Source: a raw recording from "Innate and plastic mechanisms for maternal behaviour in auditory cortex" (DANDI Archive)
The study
The authors image calcium in excitatory or inhibitory neurons of the auditory cortex of female mice while playing pure tones, recorded pup distress calls, or calls morphed to be faster or slower. They ask how much of the cortex's sensitivity to pup calls is innate, and how experience with pups and oxytocin shape it.

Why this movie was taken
It is one of many recordings made at stages of co-housing. Mouse NV25 (C57BL/6), a virgin female co-housed with a mother and litter and tested for retrieval every 12 h, was imaged 24 h after first retrieving pups. Tempo-morphed pup calls (changed interval between syllables) were played; the session label includes 'js1', listed as a prototypical call. Sound times are not stored. In vivo two-photon imaging; one grey panel shows a calcium indicator (type not recorded) in inhibitory neurons, brighter as calcium rises with firing. The clip covers 59.14 s near the end of the recording (raw frames 578-811 of 820, 3.9 per second). It is a 3-frame running mean (0.8 s), smoothed, with fixed contrast, and not corrected for motion or bleaching. Brief events are blurred in time. Scale not recorded; the picture may be rotated or mirrored.

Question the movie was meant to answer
Do inhibitory neurons change brightness while morphed calls are played, which ones, and how often?

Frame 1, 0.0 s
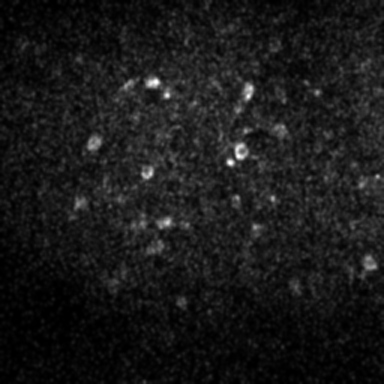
This patch of auditory cortex holds inhibitory (GABAergic) neurons scattered among excitatory cells that carry no indicator and stay dark, so only a couple of dozen labelled bodies stand out. In other work on auditory cortex, thalamic and local excitatory input drives such interneurons. Their GABA release then limits how strongly and how long neighbouring pyramidal cells fire, which helps tune the circuit to the timing of sounds such as pup-call syllables. When an interneuron fires, calcium enters through voltage-gated channels and the indicator brightens within a fraction of a second, then fades more slowly. The recording asks which of these cells respond to calls with altered syllable intervals in a virgin that began retrieving pups a day earlier.

At this moment several neurons already give a clear signal. Two near the centre appear as rings, because the indicator fills the cytoplasm and is largely kept out of the nucleus, as expected in healthy cells. The compact spot beside the brighter ring is probably a process or the edge of another cell. Dark gaps bordered by labelled cells are probably blood vessels. One frame cannot separate ongoing firing from high indicator expression, so this serves as the reference for later changes.

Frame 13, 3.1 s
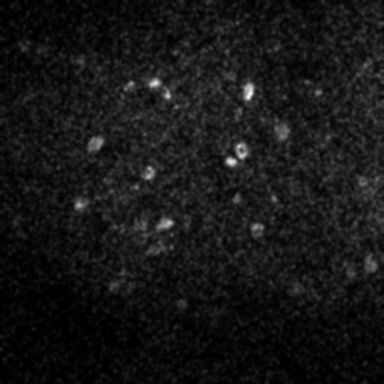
The patch is probably settling after activity that came just before the clip, and no interneuron starts a clear new burst. The diffuse signal between cell bodies, which should come largely from the labelled neurons' dendrites and axons, falls by about an eighth in the first second. The central ring loses roughly a quarter of its signal by 2 s while keeping its place. Calcium clearance after firing would do both, although without the preceding seconds the burst itself is a guess, and a slight change of focus could also dim one cell.

The compact body beside the ring brightens by about 1.5 s and falls back, and the neuron below and to the left of the topmost outlying cell gains and loses signal over the same seconds. These rises are small, and cell outlines are grainy at this light level, so neither is a secure response. The compact body is rounded enough to be a second neuron rather than a process. The brain itself barely moves, with cells sliding together by less than a tenth of a cell width.

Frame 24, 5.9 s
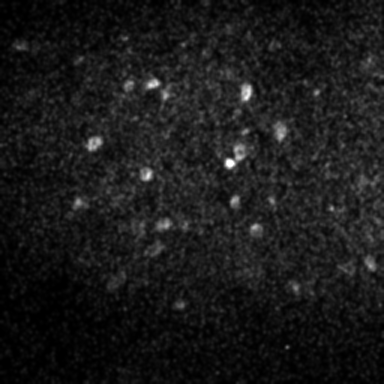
A small group of interneurons begins to brighten together in the last second, the first sign of shared recruitment. The compact neuron beside the central ring dips at about 4.6 s and then climbs by about two-thirds by 5.9 s. The small neuron below the pair roughly doubles, and the left-hand neuron and the cell to the ring's upper right also gain signal. The diffuse signal between the cells, probably from labelled dendrites and axons, starts upward too. A common input, perhaps a sound or a change in arousal, could load several cells with calcium this way.

The central ring and the ring-shaped cell to its lower left do not join, so the recruitment is selective. Movement is a weaker explanation, because the cells slide together by only about a tenth of a cell width and the fine pattern of the surrounding tissue stays the same. The right-edge neuron and the elongated neuron lower in the group do not rise. The recording carries no sound times, so the cause remains open.

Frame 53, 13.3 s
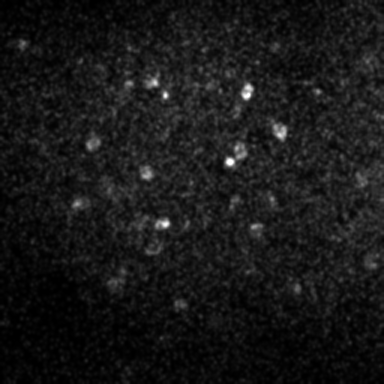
Several interneurons fire together, followed by calcium clearance. The diffuse signal from labelled processes peaks near 6.4 s, about a fifth above its earlier level and most strongly around the lower and right-hand cells. Around it, the small neuron below the central pair rises nearly fourfold by 6.4 s and the lowest neuron more than fourfold by 6.9 s. The compact neuron, the left-hand neuron and the cell to the ring's upper right rise by about 1.6-1.8-fold. The lowest neuron then falls halfway in about two seconds, as expected when calcium is cleared after a burst, while the small neuron recovers within a second.

A focal shift is unlikely to explain this, because the lowest neuron brightens and fades without changing its width or place, the surrounding fine pattern is preserved, and the two rings stay fairly steady. Most labelled cells do not join, so the shared drive reaches only part of the population.

The cell to the ring's upper right rises again near 11 s, and the elongated neuron shows modest rises near 7 s and 12 s. These are weaker and could include small changes of focus.

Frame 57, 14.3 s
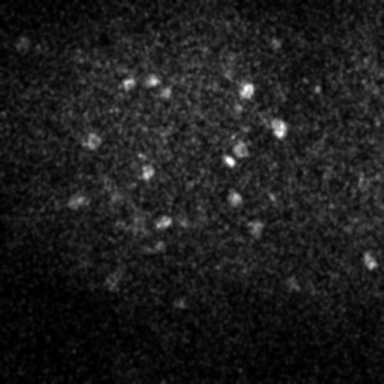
A new volley begins abruptly from about 14.1 s and recruits part of the patch. The diffuse signal between cells, probably from labelled dendrites and axons, jumps by more than a quarter in half a second. Four interneurons turn upward with it: the small neuron below the central pair, the right-edge neuron, the leftmost cell of the upper-left cluster and the cell to the central ring's upper right. Within the 0.8 s blur their onsets cannot be separated, so a common drive is more likely than unrelated bursts. A burst of spikes admitting calcium would act this fast.

The compact neuron, the central ring and the lowest neuron do not rise, so this group differs from the one active near 6.4 s. The brain slides by about a tenth of a cell width at the same moment. The animal may therefore have moved, and arousal or movement is as possible a trigger as a call. Sideways movement this small cannot brighten some cells severalfold and leave close neighbours unchanged, although a brief depth component is not excluded at the onset.

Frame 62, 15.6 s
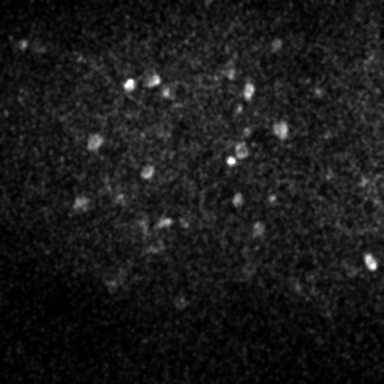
The recruited interneurons now separate by how long they fire. The diffuse signal peaks at about 14.6 s, roughly 40% above its earlier level and strongest near the upper-left cluster, then loses most of that gain within a second. The small neuron below the central pair peaks near 14.8 s at about three times its baseline and is falling by 15.6 s. The cell to the ring's upper right and, more weakly, the third cluster cell also peak between 14.6 and 15.1 s and fall.

The leftmost cluster cell instead climbs to about four times its baseline and stays there, and the right-edge neuron reaches a similar gain by 15.4 s. Sustained spikes probably replenish their calcium as it is cleared. The cluster cell brightens without changing its width or place, and its middle neighbour changes far less, which makes firing a better explanation than a new focal level. Most cells do not join. The uneven spread of the diffuse rise argues against a simple flash of stray light, and without sound times its trigger is unknown.

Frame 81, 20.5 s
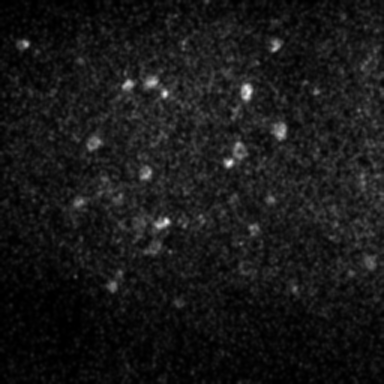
The interneuron at the right edge behaves like a cell firing in separate bursts. Its signal falls by half between 15.4 and 16.6 s, rises again by half at 17.9 s, then drops to baseline by about 19 s. Repeated calcium entry followed by clearance would produce this, and the diffuse signal stays almost flat through the second rise, so that burst is largely the cell's own.

The leftmost cell of the upper-left cluster holds its high signal until about 18.9 s, then falls toward half by 20.2 s with its width unchanged. A neuron that spikes steadily for four to five seconds and then stops would do this. The small neuron below the central pair returns to baseline over the same period.

Other cells change more slowly. The topmost outlying neuron and a faint cell above and to the left of the elongated neuron gain signal from about 17 s, the latter fading again after 19 s. The elongated neuron dips at 16.4 s and recovers by 19.5 s. Slow firing or a slight change of focus could each contribute to these. No shared volley appears after the one at 14.6 s.

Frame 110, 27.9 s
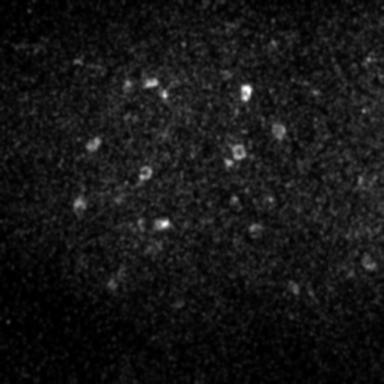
A weaker shared event occurs near 21.8 s. The diffuse signal rises by about an eighth, and the compact neuron, the left-hand neuron and the cell to the ring's upper right each gain about 40-50% at the same moment. The right-edge interneuron joins more strongly, reaching about two and a half times its baseline by 22.5 s and falling halfway by 24.1 s. A brief common drive followed by calcium clearance fits, while the central ring and its lower-left neighbour do not rise with them.

The compact neuron's peak is short. It falls back by about 22.5 s and then declines further, to less than half its peak by 25.5 s. The topmost outlying neuron, which has brightened gradually, reaches its highest level so far near 23 s and is dim again by 27 s. The cell to the ring's upper right weakens over the same seconds.

These slow joint declines could mean that ongoing firing falls in several cells, but a slight drift of the plane could also contribute, since the brain slid sideways by about an eighth of a cell width near 20.5 s. The elongated neuron dips near 23 s and recovers by 26.6 s without a clear cause.

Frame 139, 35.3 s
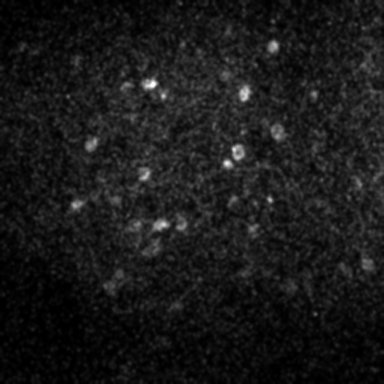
The patch is quiet for most of this interval, then several interneurons begin to brighten together from about 34.6 s. The compact neuron first shows a separate transient, rising nearly twofold by 31.5 s and falling by 32.8 s while the ring stays low. The diffuse signal is near its lowest level around it, so a burst in this cell is a better reading than a field-wide event.

From 34.6 s the topmost outlying neuron rises more than twofold by 35.3 s. The central ring, the middle cell of the upper-left cluster and the faint cell to the right of the elongated neuron gain signal with it, and the diffuse signal climbs by about a fifth. The compact neuron is only starting to rise. Common input could recruit these cells, since they brighten in place and the surrounding fine pattern does not change. The left-hand neuron and the ring-shaped cell to the ring's lower left stay out.

The elongated neuron is not steady: it peaks near 29.7 s, loses about a third of its signal by 33 s and does not share the first second of the new rise.

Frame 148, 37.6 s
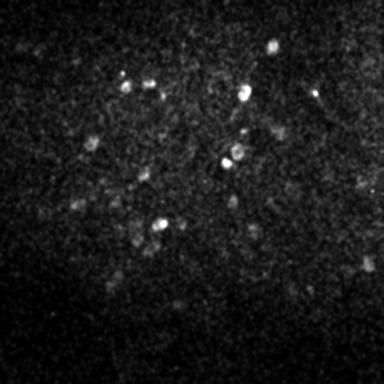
Two shared volleys follow each other about two seconds apart. The diffuse signal peaks near 35.7 s at about a third above its earlier level, falls back by 36.9 s and rises again by 37.6 s. In the first, the compact neuron doubles, the faint cell to the right of the elongated neuron more than doubles, the other outlying cell triples and the topmost outlying neuron reaches about five times its baseline at 36.4 s. The central ring rises by about half and falls back with them. Calcium entry in a synchronously driven subset, followed by clearance, fits these rises.

The second volley recruits a partly different set. The compact neuron, the ring, the other outlying cell and the topmost neuron rise again, and the leftmost upper-left cluster cell, the elongated neuron and the neuron below and left of the topmost outlier join. A thin process, probably a dendrite, appears beneath that last neuron from 36.9 s. Calcium in the dendrite or a small focal change could reveal it.

The topmost neuron keeps its width and place as it brightens, so focus is an unlikely main cause. The cell to the central ring's upper right fades, so recruitment remains selective.

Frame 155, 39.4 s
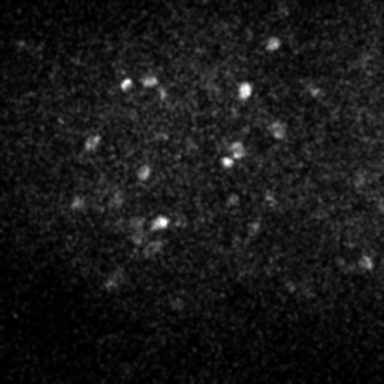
The second volley runs down in some interneurons while others keep firing. The topmost outlying neuron declines from its renewed rise near 37.9 s to about two-thirds of that level by 39.4 s with its width unchanged, as expected when calcium is pumped out after firing. The other outlying cell peaks at about 38.4 s and then weakens.

The leftmost cell of the upper-left cluster is still climbing, reaching about four times its earlier baseline at 38.7 s, and it stays bright in place. It is therefore among the clearest active cells here. The neuron below and to the left of the topmost outlier and the elongated neuron also hold the higher levels they reached during the volley, probably through continued spikes. The compact neuron dips and recovers once, then remains bright.

The diffuse signal stays raised until about 38.4 s and falls by 39.4 s. The patch slides by about a seventh of a cell width at the end, so changes in thin processes, such as the fading dendrite-like line, may reflect small movement.

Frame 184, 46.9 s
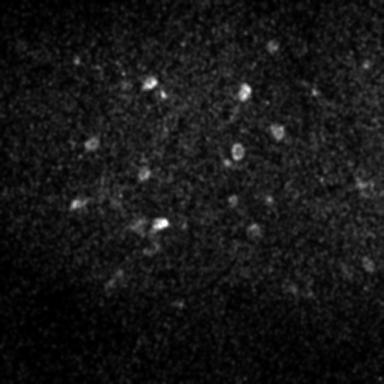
The patch returns to a quieter state as several interneurons clear calcium. The leftmost upper-left cluster cell falls halfway from its peak by 40.7 s and reaches baseline by about 43 s without changing its width, which fits firing that has ended. The compact neuron drops quickly by 39.9 s and reaches a low level by 42.8 s. Its rise at 45.6 s is small, and the ring does not change enough in the opposite direction to make it a focal artefact.

The right-edge interneuron probably fires again: it nearly doubles by 40.7 s and falls by 41.5-42.0 s, while the diffuse signal changes little. This burst therefore looks largely specific to that cell. A weak rise near 43 s is less certain.

The elongated neuron holds the raised level it reached near 37.5 s, about 1.6 times what it showed before. Such a step is hard to explain by high expression alone and suggests sustained firing, although a slight change in depth could add to it. The neuron below and left of the topmost outlier also stays bright, with peaks near 41.5 and 43.5 s. The topmost outlier stays low, and no field-wide volley appears.

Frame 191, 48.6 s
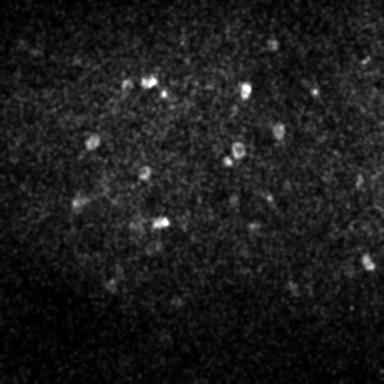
Another shared volley is beginning, after a slow build-up in one cell. The right-edge interneuron is dim at 46.9 s and climbs steadily to more than twice that level by 48.6 s, as expected if a new train of spikes lets calcium in faster than it is cleared. This is at least its fifth rise, counting those near 15.4, 17.9, 22.5 and 40.7 s, and it starts more than a second before the others.

From about 48 s the diffuse signal from labelled processes rises by nearly a third. The middle cell of the upper-left cluster brightens by about half, while its leftmost neighbour and the other outlying cell more than double. The left-hand neuron and the compact neuron gain modestly. Shared input reaching a subset would do this, and the upper-left cluster lies where the diffuse rise is strong.

The central ring and the ring-shaped cell to its lower left stay nearly level, so the volley is again selective. Sideways movement is small, and the surrounding fine pattern is preserved to this point.

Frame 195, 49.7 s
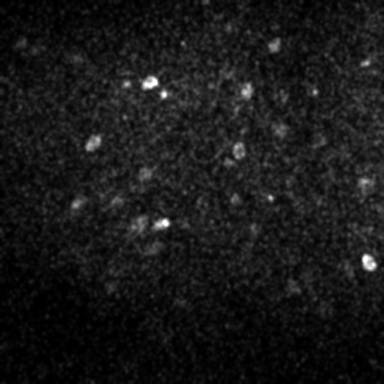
Strong firing in a few interneurons now overlaps with a probable brief shift of the brain. The middle cell of the upper-left cluster reaches nearly twice its quiet level at 49.2 s and stays high, and the right-edge interneuron keeps climbing to almost five times its resting signal. Continued spiking could sustain both, since they gain while many of their neighbours lose signal. The diffuse signal peaks near 48.9 s, about a third above its earlier level, and falls back by 49.7 s.

At about 49.4 s many other cells dim together: the central ring, the compact neuron, the ring-shaped cells to the ring's lower left and upper right, and the neuron below and left of the topmost outlier. At the same time a faint body gains signal beside the elongated neuron, the fine pattern of the tissue departs further from its usual form than at any other point so far, and the patch slides by about a tenth of a cell width. A small movement in depth is therefore likely. A short wave of inhibition or falling input could also dim several interneurons, but it would not explain the changed tissue pattern.

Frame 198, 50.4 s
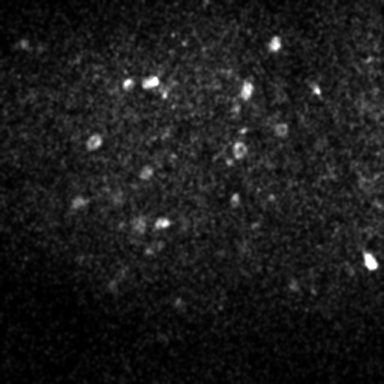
A new volley recruits several interneurons from about 50 s. The topmost outlying neuron more than doubles in 0.7 s, the other outlying cell and the leftmost upper-left cluster cell also at least double, and the diffuse signal recovers by about a tenth. The middle cluster cell remains high and the right-edge interneuron climbs further, to more than five times its resting level. It is now clipped at the top of the display range, so its true gain is larger. Common input driving a subset fits this joint rise.

Movement probably contributes but does not explain the whole pattern. The central ring and the neuron below and left of the topmost outlier regain signal, as a return toward the earlier depth would allow. However, the ring-shaped cells to the ring's upper right and lower left and the compact neuron stay dim, so the tissue has not simply returned to its previous plane. Thin processes beside the ring are visible, and either calcium in them or a slightly different depth could reveal them. The brightest cells are therefore likely to be active, with their exact amplitudes uncertain.

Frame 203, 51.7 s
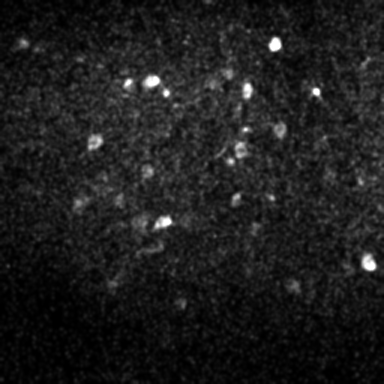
This is the strongest joint activity of the clip so far. The diffuse signal peaks again near 51.6 s, about 40% above its quiet level, and several interneurons are bright at once. The topmost outlying neuron and the right-edge interneuron reach at least five or six times their resting signal, both clipped by the display. The other outlying cell and the leftmost upper-left cluster cell also reach several times baseline, and the middle cluster cell stays near double. The left-hand neuron and the elongated neuron rise by about half between 50.7 and 51.7 s. Shared drive reaching part of the population fits, with repeated spikes keeping calcium high between the two diffuse peaks near 50.5 and 51.6 s.

Recruitment is still selective: the compact neuron and the ring-shaped cells to the ring's lower left and upper right remain low. The tissue pattern differs from that before 49 s, and a curved process, probably a dendrite, appears below the elongated neuron, so a slight change of depth may help hide some cells and reveal others. It is an unlikely cause of the repeated diffuse peaks. Arousal, movement or a sound could be the trigger.

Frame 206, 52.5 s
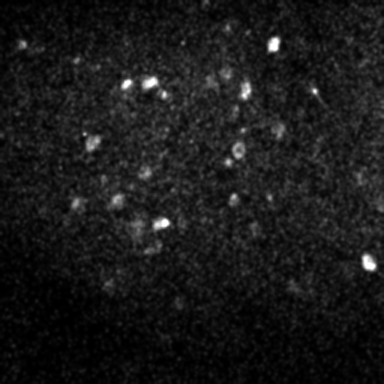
The volley near 51.6 s is ending in the diffuse signal but not in every interneuron. The signal between cells falls by about a sixth within the interval, and the other outlying cell and the left-hand neuron weaken with it, as expected when synchronous input stops and calcium is cleared. The topmost outlying neuron, the right-edge interneuron and the leftmost upper-left cluster cell stay very bright. Continued spikes could hold them there, although the topmost and right-edge cells are clipped by the display, so an early decline could be hidden.

One cell rises late. The faint neuron above and to the left of the elongated cell more than doubles from 51.7 to 52.5 s. This could be firing triggered during or after the volley, but the tissue has not regained its earlier plane, so a more central cut remains possible. The patch also slides by about a tenth of a cell width, which may explain the disappearing processes beside the central ring and below the elongated neuron. The ring itself changes little.

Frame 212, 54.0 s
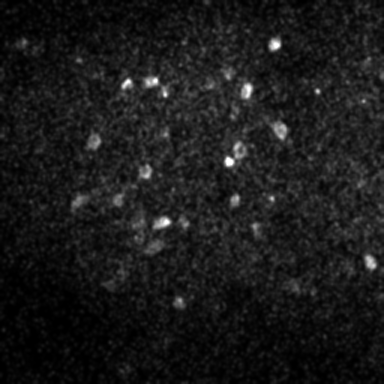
Activity passes from one set of interneurons to another. The right-edge interneuron, bright for about four seconds, falls to half its peak by 53.5 s. The middle upper-left cluster cell and the topmost outlying neuron also fall by about a third, as calcium clearance after firing would produce. Meanwhile the compact neuron beside the central ring rises from a low level at 52.7 s to about four times the signal it had near 51 s, and the lowest neuron more than doubles by 54.0 s. The ring stays nearly level as its neighbour brightens, so this is not a simple exchange of light between the two.

Some of the hand-over may be movement. The ring-shaped cells to the ring's upper right and lower left, dim since about 49.5 s, recover together with the compact neuron while cells that had brightened weaken. A return toward the earlier depth would do that. The rise in the lowest neuron is harder to explain this way, because it had remained faint both before and during the shift. No new peak appears in the diffuse signal, which stays slightly above its quiet level.

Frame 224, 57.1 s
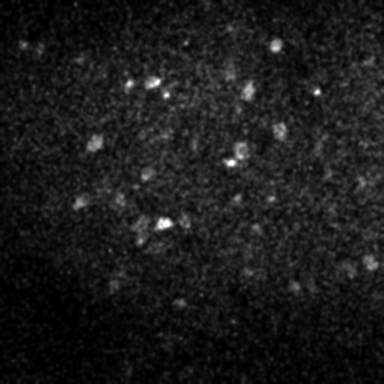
The lowest interneuron completes a second clear transient. It peaks at about 54.5 s, more than three times its baseline, and falls halfway within a second while keeping its width and place. A burst of spikes followed by calcium clearance fits, as it did near 7 s. The right-edge interneuron finishes its long decline by about 55.8 s and shows only a small rise near 56.5-57 s.

The other outlying cell fires next. Its compact signal rises about threefold to a peak at 56.6 s and falls quickly, and the neuron below and left of the topmost outlier gains about a third near 56 s before dimming. The diffuse signal is flat during most of this, so these look like individual bursts rather than a field-wide volley, although it starts upward again by 56.8 s.

The compact neuron stays at a high plateau until about 55.8 s, probably through sustained firing, then loses about a quarter of its signal by 57 s. That loss coincides with a slide of about an eighth of a cell width, so clearance and movement cannot be separated. The cell to the ring's upper right weakens then too.

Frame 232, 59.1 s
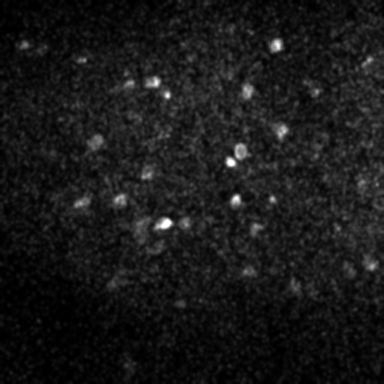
A last, modest shared rise opens this interval. The diffuse signal peaks near 57.3 s, about an eighth above its previous level, and the elongated neuron peaks with it. The compact neuron, the faint cell to the right of the elongated neuron and the cell to the central ring's upper right rise by about 58.4 s, and the ring gains slightly. A common drive would recruit them at nearly the same time. The compact neuron's recovery also makes its earlier weakening partly attributable to the brief slide of the tissue.

Two cells brighten as the clip ends. The small neuron below the central pair triples from 57.1 to 59.1 s, and the faint neuron above and left of the elongated cell doubles from 58.4 s. Spikes admitting calcium could do both, but the clip stops before any decay can test it. The other outlying cell returns to baseline, and the leftmost upper-left cluster cell peaks near 58.4 s and falls.

Over the minute, interneurons have fired both alone and in small groups locked to diffuse rises. Linking either to morphed calls would need sound times.

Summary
In other work, auditory cortex interneurons are driven by thalamic and local excitation, and their GABA limits and times pyramidal firing. Here their spikes let in calcium, which brightens the indicator until the cell clears it. Over the minute, interneurons brightened both alone and in small groups. The diffuse signal between cell bodies, probably from labelled dendrites and axons, rose across much of the patch near 6.4, 14.6, 21.8, 35.7, 37.6, 48.9, 51.6 and 57.3 s, by about an eighth to two-fifths. Different subsets joined: the lowest, small and compact neurons at 6.4 s; the small, right-edge and leftmost cluster cells at 14.6 s; the topmost, compact, ring and other outlying cells at 35.7 s; the right-edge, topmost, cluster and other outlying cells between 48 and 53 s. Other bursts belonged mainly to one cell, such as the right-edge neuron at 17.9 and 40.7 s and the lowest neuron at 54.5 s. The strongest cells rose three- to sixfold, often keeping their width and place. The brain slid by less than a quarter of a cell width in all. A small depth shift is likely around 49-53 s, when several cells dimmed together, but is not needed for most transients. No volley recruited most cell bodies.

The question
The movie answers this partly. Several interneurons clearly change brightness. The right-edge cell has at least five rises (15.4, 17.9, 22.5, 40.7 and a long one at 48-53 s). The leftmost upper-left cluster cell has three main ones (14-20, 37-41 and 50-54 s), and the topmost outlier two strong ones (36.4 and 50-54 s) and a slow weak one near 23 s. The lowest neuron has two (6.9 and 54.5 s). The small neuron has two (6.4 and 14.8 s) and a third starting at 59 s. The compact neuron has several, clearest at 6.7, 31.5, 35.8 and 53-56 s. Compare 13.3 with 15.1 s, and 46.9 with 51.7 s. Counts are least certain at 49-53 s, and averaging blurs brief or closely spaced events. Small groups of cells rise with the diffuse signal more often than chance would give, so shared drive is present. Whether morphed calls supplied it cannot be answered without sound times. The intervals are irregular, and two other clips of this mouse and one of another mouse also show irregular diffuse rises.

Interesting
1. The diffuse rises are uneven in space: the one at 6.4 s is strongest among the lower cells, and the one at 14.6 s near the upper-left cluster. In visual cortex, such signals reflect the pooled activity of many processes and are coherent over at least 200 micrometres (PMC5519560). Here they could carry shared input to the interneuron network from a call, arousal or movement. Confidence is moderate that they are calcium and low for the cause. Sound times with running and pupil records would test it.

2. From about 48 s the right-edge neuron stays bright for several seconds, others join it, and the ring-shaped cells at the central ring's lower left and upper right dim. In auditory cortex, individual somatostatin and other neurons can go up or down as arousal increases (PMC10216262), so a change of state could do this. A depth shift could also produce the dimming. Confidence is moderate for activity in the bright cells and low for suppression in the dim ones. Volumetric imaging with a calcium-independent marker, then subtype staining, would separate them.

3. The compact neuron and the ring it touches share only a little of their variation: they rise together at 35.7 s but the compact neuron fires alone at 31.5 and 53-56 s. Electrical coupling was found in about a fifth of interneuron pairs tested in layer 5 of somatosensory cortex (PMC5511827), but touching bodies need not be strongly coupled. This pair may mostly receive different input. Confidence is low, because their signals partly overlap in the image. Paired patch recordings in slices would test it.

